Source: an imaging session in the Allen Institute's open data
# Cortical feedback cells follow a film, and a few switch on when it stops

The neurons that carry feedback from visual cortex to the thalamus have a reputation for saying little. Many fire rarely, and some seem to ignore visual stimuli altogether. In one mouse that ran almost without pause through 76 minutes of films, they behaved quite differently. All 153 cells measured followed the film, so faithfully that one second of their activity nearly always revealed which second was playing.

Nine of them worked in reverse. They were strongly active in front of a blank screen, shut down when the first film began, and came back when the last one ended. During the films they rose in the lulls left by their neighbours. This patch of cortex therefore seems to have something to tell the thalamus even when there is nothing to see. Running nudged individual cells up or down and left their total activity nearly unchanged.

## The circuit and the experiment

Signals from the eye reach primary visual cortex through the lateral geniculate nucleus of the thalamus. Corticothalamic neurons in layer 6, the deepest cortical layer, send axons back. Other work shows that they excite thalamic relay cells directly and inhibit them indirectly through the thalamic reticular nucleus. They also recruit interneurons that turn down the cortex above them (Olsen et al., 2012; Bortone et al., 2014). When their feedback is suppressed during films, geniculate cells respond more weakly and fire more in bursts (Spacek et al., 2022).

Here the Ntsr1-Cre line, which marks these neurons, was used to express the calcium indicator jGCaMP8s in a four-month-old female mouse. A field 400 µm across in primary visual cortex was imaged 38 times a second, at a nominal depth of 460 µm. That is shallow for layer 6, so the cells' identity rests on the genetic label. Activity is given as the percentage rise in a cell's fluorescence above its baseline, after removing the glow of the surrounding axons and dendrites. The indicator takes about a second to fade, so some timings use estimates of the underlying firing.

The mouse watched passively, with no task or reward. It saw 55 clips once each, 49 minutes in all. Midway through, an 81-second film played 20 times in a row. No film played for about seven seconds at each end of the recording, when the screen was presumably blank. The mouse ran for 95% of the time, at a median 27 cm/s, so nearly everything below describes an active animal.

The films themselves were unavailable, and the features that drove the cells are unknown. However, a second imaging plane near the brain surface, which showed only a faint ghost of the deep cells, caught a trace of stray light from the screen. That provided a rough record of screen brightness and a check on timing.

## 1. Every measured cell follows the film

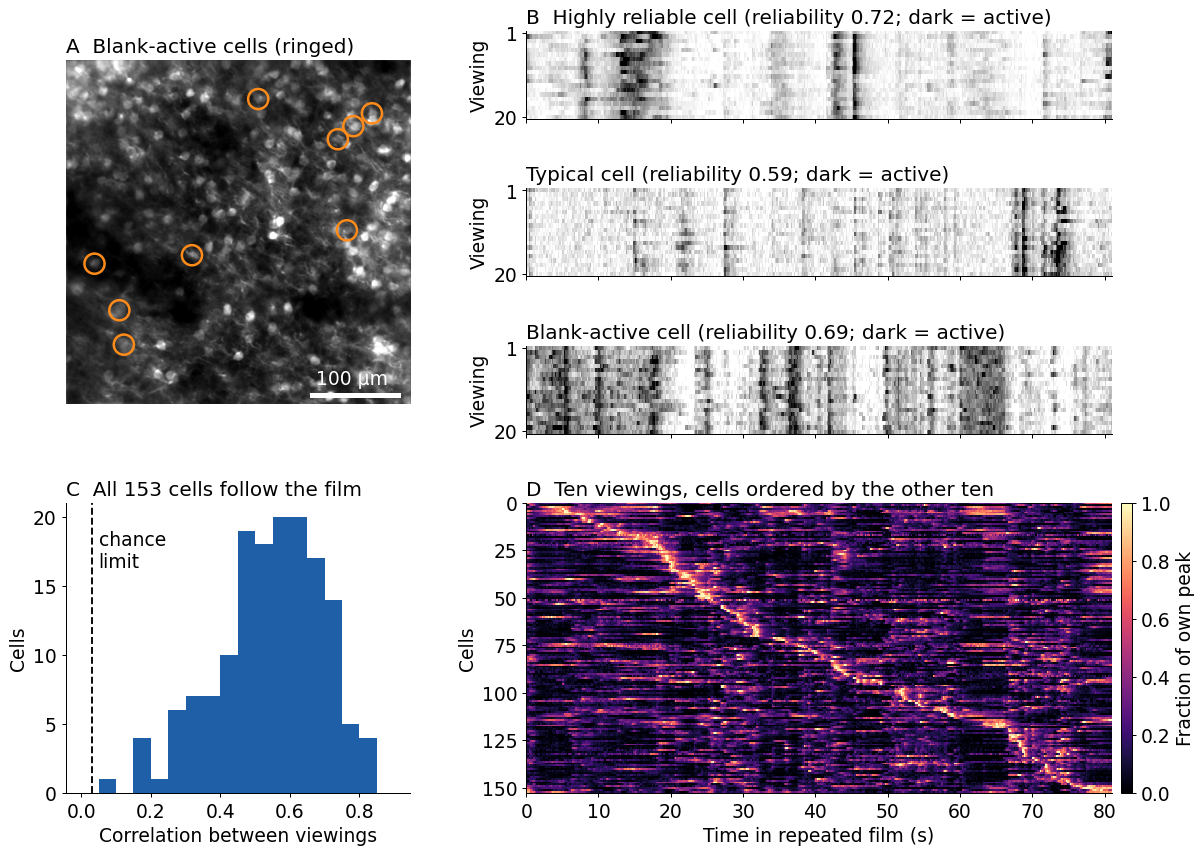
Most cells answered a handful of moments in the repeated film and answered them again on the next viewing (panel B). A cell's time course on one viewing correlated with its time course on another at a median of 0.57, where chance rarely exceeded 0.03. All 153 cells beat chance, and 141 exceeded 0.3 (panel C). The film accounted for 58% of a typical cell's variation from one half-second to the next. This reliability belonged to the cells themselves: it was still 0.53 after discarding everything they had in common with the surrounding glow.

The responses were large and selective. A typical cell roughly doubled its fluorescence at its best moment, but spent only 7% of the film above half that peak. At no moment were more than a fifth of the cells above half their peaks. Different cells preferred different moments, and together they covered the whole film (panel D).

The population was therefore very informative. Its pattern on a single viewing identified the correct second out of 81 on 94% of occasions. Twenty cells picked at random managed 70%.

Layer 6 corticothalamic cells are known for low firing rates and sharp tuning (Vélez-Fort et al., 2014). A sharply tuned cell can look silent when tested with a few patterns, whereas a varied film will eventually show it something it prefers. That, together with the animal's sustained activity, probably explains the responsiveness here. Selection must also contribute. Silent cells are easily missed in imaging, so these figures describe the detectable cells, and a silent population may lie among them.

## 2. A small group is most active in front of a blank screen

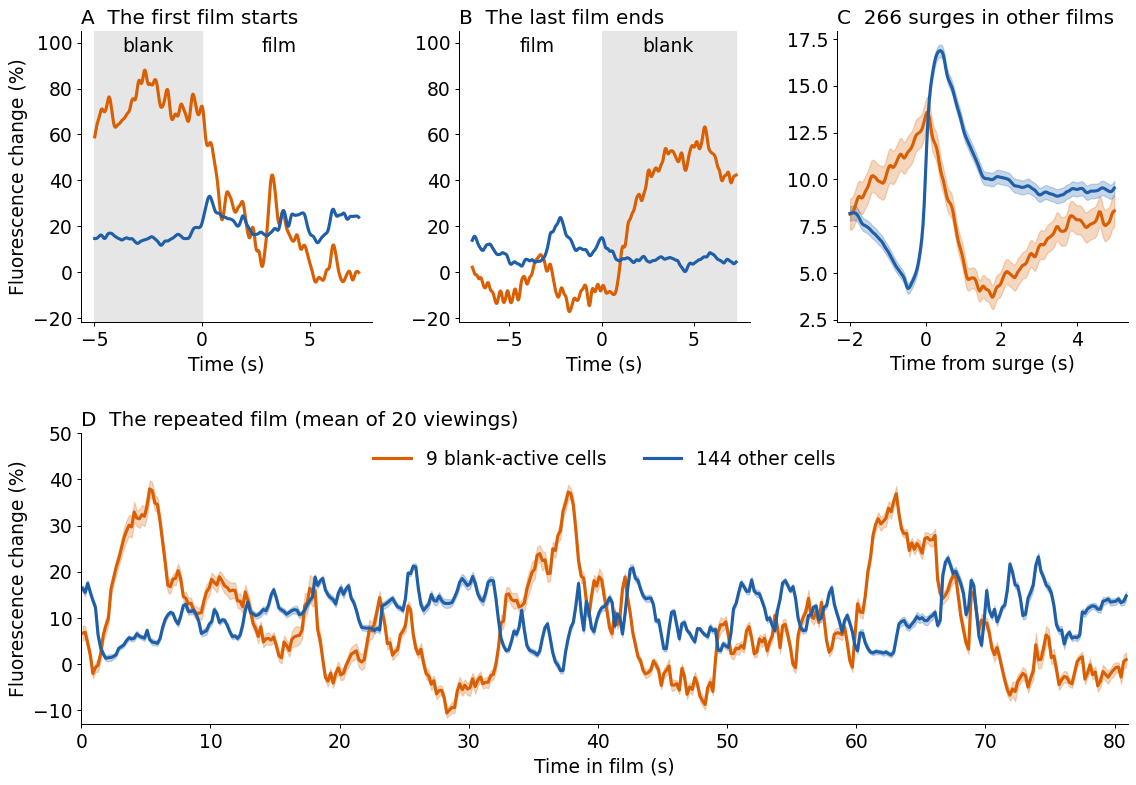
Nine cells, 6% of the sample, were more active during both blank periods than during nine-tenths of the films. These blank-active cells stood 73% above baseline before the first film and 49% above it after the last, against an average of 8% during the films. For the other 144 cells the figures were 15%, 5% and 10%. The whole field was unusually bright as the recording began, which inflates the first blank. Even so, pairing that blank with a random stretch of film typically yielded two such cells, and nine or more only 5% of the time.

When the first film started, the blank-active cells lost half their signal in about 0.75 seconds (panel A). When the last film ended, they stayed down for about 0.8 seconds and then climbed to a plateau over the next two to three seconds (panel B). Their estimated firing switched on within about half a second, so the slow climb is mostly the indicator building up. The mouse had yet to start running steadily in the first blank, but it was running at over 40 cm/s as the final climb began, so rest did not cause that rise. Nor did the background: all nine cell bodies brightened while the glow around them changed by less than 1% on average.

They were scattered among the other cells with no detectable clustering (first figure, panel A). They followed the repeated film as reliably as the rest, but in broader stretches, spending 20% of it above half their peak. They are probably the end of a continuum. Even among the other cells, those more active in the blanks followed the population's rises and falls less closely (correlation −0.42).

Corticothalamic cells that are suppressed by visual stimuli have been described before (Augustinaite and Kuhn, 2020). The likeliest account is that they fire steadily when left alone, and that a patterned scene either inhibits them or withdraws their excitation. The two blanks were brief and each occurred only once, so the stronger evidence comes from what the same cells did during the films.

## 3. The blank-active cells rise in their neighbours' lulls

Three times in the repeated film, the main population fell quiet and the blank-active cells swelled over several seconds to nearly 40% above baseline (panel D above). Being few, they made up only about a sixth of the signal that the others lost. Over the whole film, the two groups' average responses correlated at −0.47. Nine cells drawn at random typically correlated with the remainder at +0.45, and none of 2,000 such draws was as negative as the real group. The opposition shows only once the shared background glow is removed, but it survives a lighter correction (−0.40). The link also holds in reverse: the nine cells most opposed to the population in this film, five of them from the group, stood 58% above baseline in the final blank against 13% during the films.

The clips seen only once showed a weaker version of the same relation. There the two groups were nearly unrelated at the same instant (−0.08, against +0.50 for random groups) and most opposed when the blank-active cells were measured about a second later (−0.26). After 266 sudden surges in the main population, the blank-active cells dropped on average from 11% to 4% above baseline within one to two seconds (panel C). They also kept company with one another. Pairs within the group correlated at 0.28, against 0.05 for pairs of other cells.

An obvious mechanism would be competition, since corticothalamic cells excite local inhibitory neurons. Chance fluctuations gave no sign of it. When the main population happened to be more active than usual for a given moment of the film, the blank-active cells were not pushed down, either then or over the following five seconds. The groups instead fluctuated together (+0.37), although nearly all of this was shared with the background glow and only +0.07 remained without it. Weak competition could hide beneath such a common signal.

The opposition may instead arrive with the visual input. It could come from inhibition driven directly by the thalamus, or from thalamic cells that are themselves suppressed by contrast. Both are guesses. A simple preference for light explains little of it, as the group's activity correlated only weakly with screen brightness in the clips seen once (about 0.16).

## 4. The cells keep up with the scene and do not tire of it

At the 54 changes from one clip to the next, the population gave a small, brisk response. It reached half its height about 70 ms after the screen changed, with an uncertainty of about 20 ms either way. Such speed fits drive from the thalamus or from an early cortical stage.

The previous clip left little behind. The pattern across cells just before a change correlated with the pattern one second later at 0.26, and two seconds later at 0.12. Between three and ten seconds the correlation averaged 0.01. Much of even this short tail is probably the indicator fading. In estimates of the underlying firing, the resemblance fell to 0.06 within half a second, compared with 0.24 over the same interval at arbitrary times. The correlation never swung clearly negative, as it should if recently active cells were left fatigued.

Twenty consecutive viewings did not wear the responses down either. They were a median 13% larger in the last five viewings than in the first five, and grew in 123 of the 153 cells. This should not be read as learning, because the cells' resting brightness rose by 15% over the same period and the cause could be optical. The pattern itself held steady. Responses from the first five viewings identified the correct second in the last five 89% of the time.

Over this half hour, then, the feedback cells mainly reported the present scene. Their tuning appears to rest on stable inputs that repetition does little to weaken.

## 5. Running nudges cells in both directions

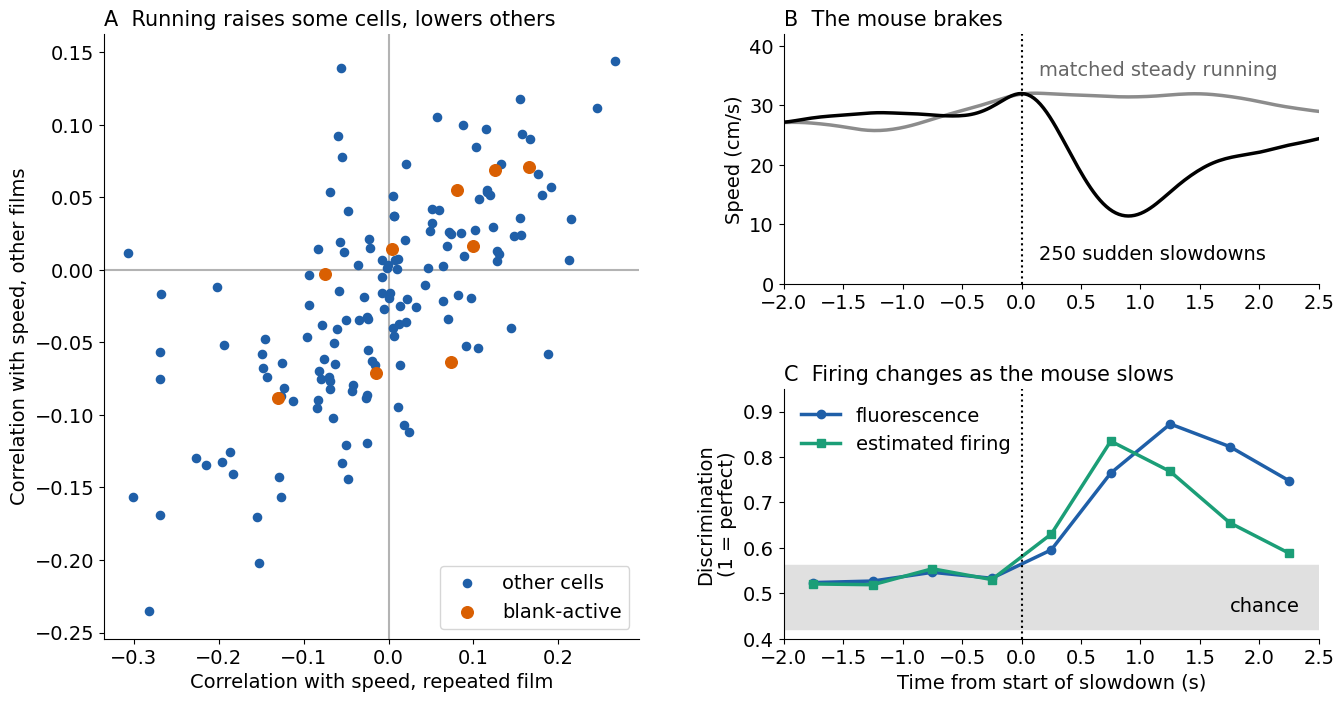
The mouse stood still for only 102 seconds of the repeated film, over half of it in two viewings. In those pauses the population averaged 12.1% above baseline. At the same moments of the film on running viewings, it averaged 12.0%.

That flat average hid opposing changes. With the film's effect set aside, 40 cells became more active at higher speeds and 47 became less active, where chance would give about seven in total. Each cell tended to keep its preference in the clips seen once, and the two measurements agreed across cells at 0.65 (panel A). The blank-active cells fell on both sides. Speed mattered about three times more when the film was driving a cell than when the cell was quiet, which fits a change in response strength better than a shift of focus.

The effects were modest. Speed explained a further 0.5% of a typical cell's variation, beside the film's 58%, and more than 5% in only a handful of cells. Stopping did make the population less faithful to its usual pattern for that moment of the film: the match fell from 0.76 to 0.65.

Earlier work found that behavioural state affects these neurons in diverse ways (Augustinaite and Kuhn, 2020). It also found that running still alters thalamic responses when cortical feedback is suppressed (Spacek et al., 2022). The balance seen here suggests one reason, since feedback whose total does not rise with running is a poor carrier of a general boost. Neuromodulators may excite some of these cells directly while inhibiting others through interneurons. The pauses were short, however, and a mouse pausing between sprints probably stays alert. Real drowsiness might have a much larger effect.

## 6. The cells change in step with braking

The mouse braked sharply 250 times, losing at least 15 cm/s within half a second (panel B above). In the half-second before braking, the population pattern could not be told apart from that during steady running at a matched speed. Discrimination scored 0.53, on a scale where 0.5 is chance and 1 is perfect. In estimated firing it peaked at 0.83 between half a second and one second after braking began, just as the mouse reached its slowest. The fluorescence, which trails firing, peaked at 0.87 in the next half-second (panel C).

The cells that rose during braking were largely those that preferred low speeds. The change in firing and the fall in speed were both half complete after roughly 0.4 seconds. With no clear lead or lag, the cells could be receiving a motor or arousal signal, or responding to an accompanying shift of gaze. Movement of the tissue may also contribute.

The film also had a small hold on the mouse. Its speed changes repeated weakly from viewing to viewing (correlation 0.06, above chance). At the most effective moment, about 67 seconds in, it slowed by an average of 11 cm/s while the population surged. Such scenes explain little of the braking signal, however. Within the repeated film, discrimination fell only from 0.94 to 0.92 when the film's effect was set aside.

## 7. Cells with similar tastes fluctuate together

A cell's departures from its usual response were only weakly shared with the population at large. The average pair correlated at 0.03. The sharing grew steadily the more two cells liked the same scenes.

The 108 most similar pairs in the clips seen once, about 1% of all pairs, had fluctuations in the repeated film that correlated at 0.17. Of those pairs, 83 lay more than 100 µm apart, so light spilling between neighbours cannot explain them. Distance mattered little in general. Fluctuations correlated at 0.05 for cells within 25 µm and 0.03 for cells more than 200 µm apart.

The population's average fluctuation predicted just 2% of a typical cell's variability. A weighted selection of other cells predicted 17% on held-out viewings, and still 11% after allowing for running, slow drift and the background glow.

Each cell thus fluctuates most with similarly tuned partners scattered across the field, and little common gain remains once the glow is removed. Shared input to similarly tuned cells is the probable cause. Eye movements are a serious alternative, because a shift of gaze would change the image for such cells together, and gaze was not available for this session.

## 8. Occasionally the whole field rings at 4 to 5 Hz

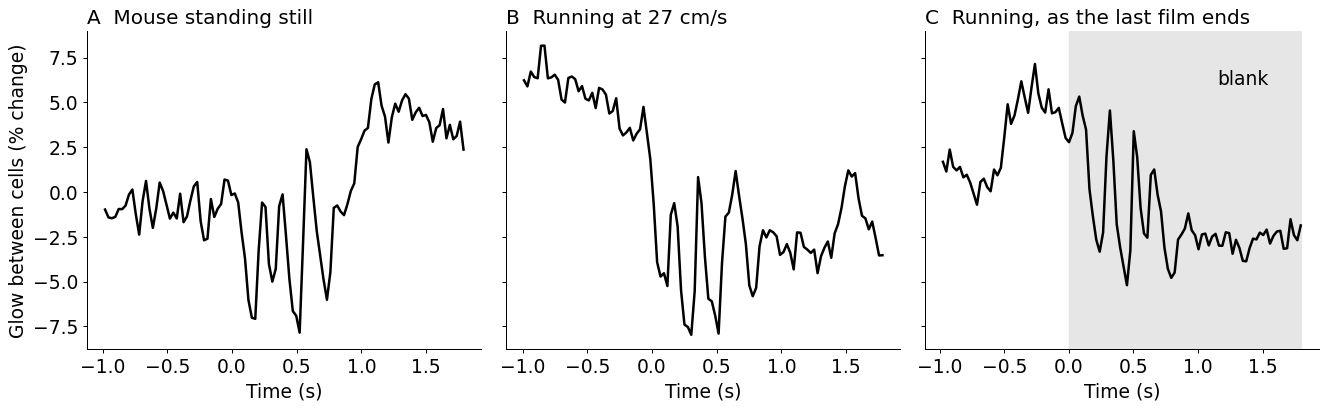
On a few occasions the glow between the cell bodies, which pools many labelled axons and dendrites, broke into three or four large waves. The five strongest bouts ran at 4.1 to 5.2 Hz and lasted about a second or less. They swung by 7 to 9%, six to eight times the usual amplitude at those frequencies, and moved the same way across the field. The screen's stray light showed no matching flicker.

Two bouts occurred while the mouse stood still, although stillness made up only 3% of the session. The other three occurred at 27 to 44 cm/s. One began just as the last film ended (panel C), and it filled the 0.8 seconds during which the blank-active cells had yet to rise.

The bouts resemble the 3–5 Hz rhythm of mouse visual cortex, which has been tied to the loop between cortex and thalamus (Einstein et al., 2017; Nestvogel and McCormick, 2022). A guess, resting on that one bout, is that a sudden loss of visual drive can set this loop ringing even in a running animal. The mouse's stride had a similar frequency, however, so the bouts during stillness are the safer evidence of a neural rhythm.

## What the thalamus may be hearing

In this one mouse, the feedback population carried a fast, detailed and repeatable account of the current scene. A minority of cells carried a more sustained, opposite signal that grew when the rest fell quiet. Movement adjusted individual cells in both directions and left the total nearly unchanged.

One possibility is that the two signals share a job. Steady corticothalamic input is thought to keep relay cells depolarised and out of their bursting mode. Blank-active cells could supply some of that input when the scene offers little, and hand over to the selective cells when it offers more. The thalamus was not recorded here, so this remains a hypothesis. It predicts that silencing the blank-active cells would affect the thalamus most in front of an empty screen.

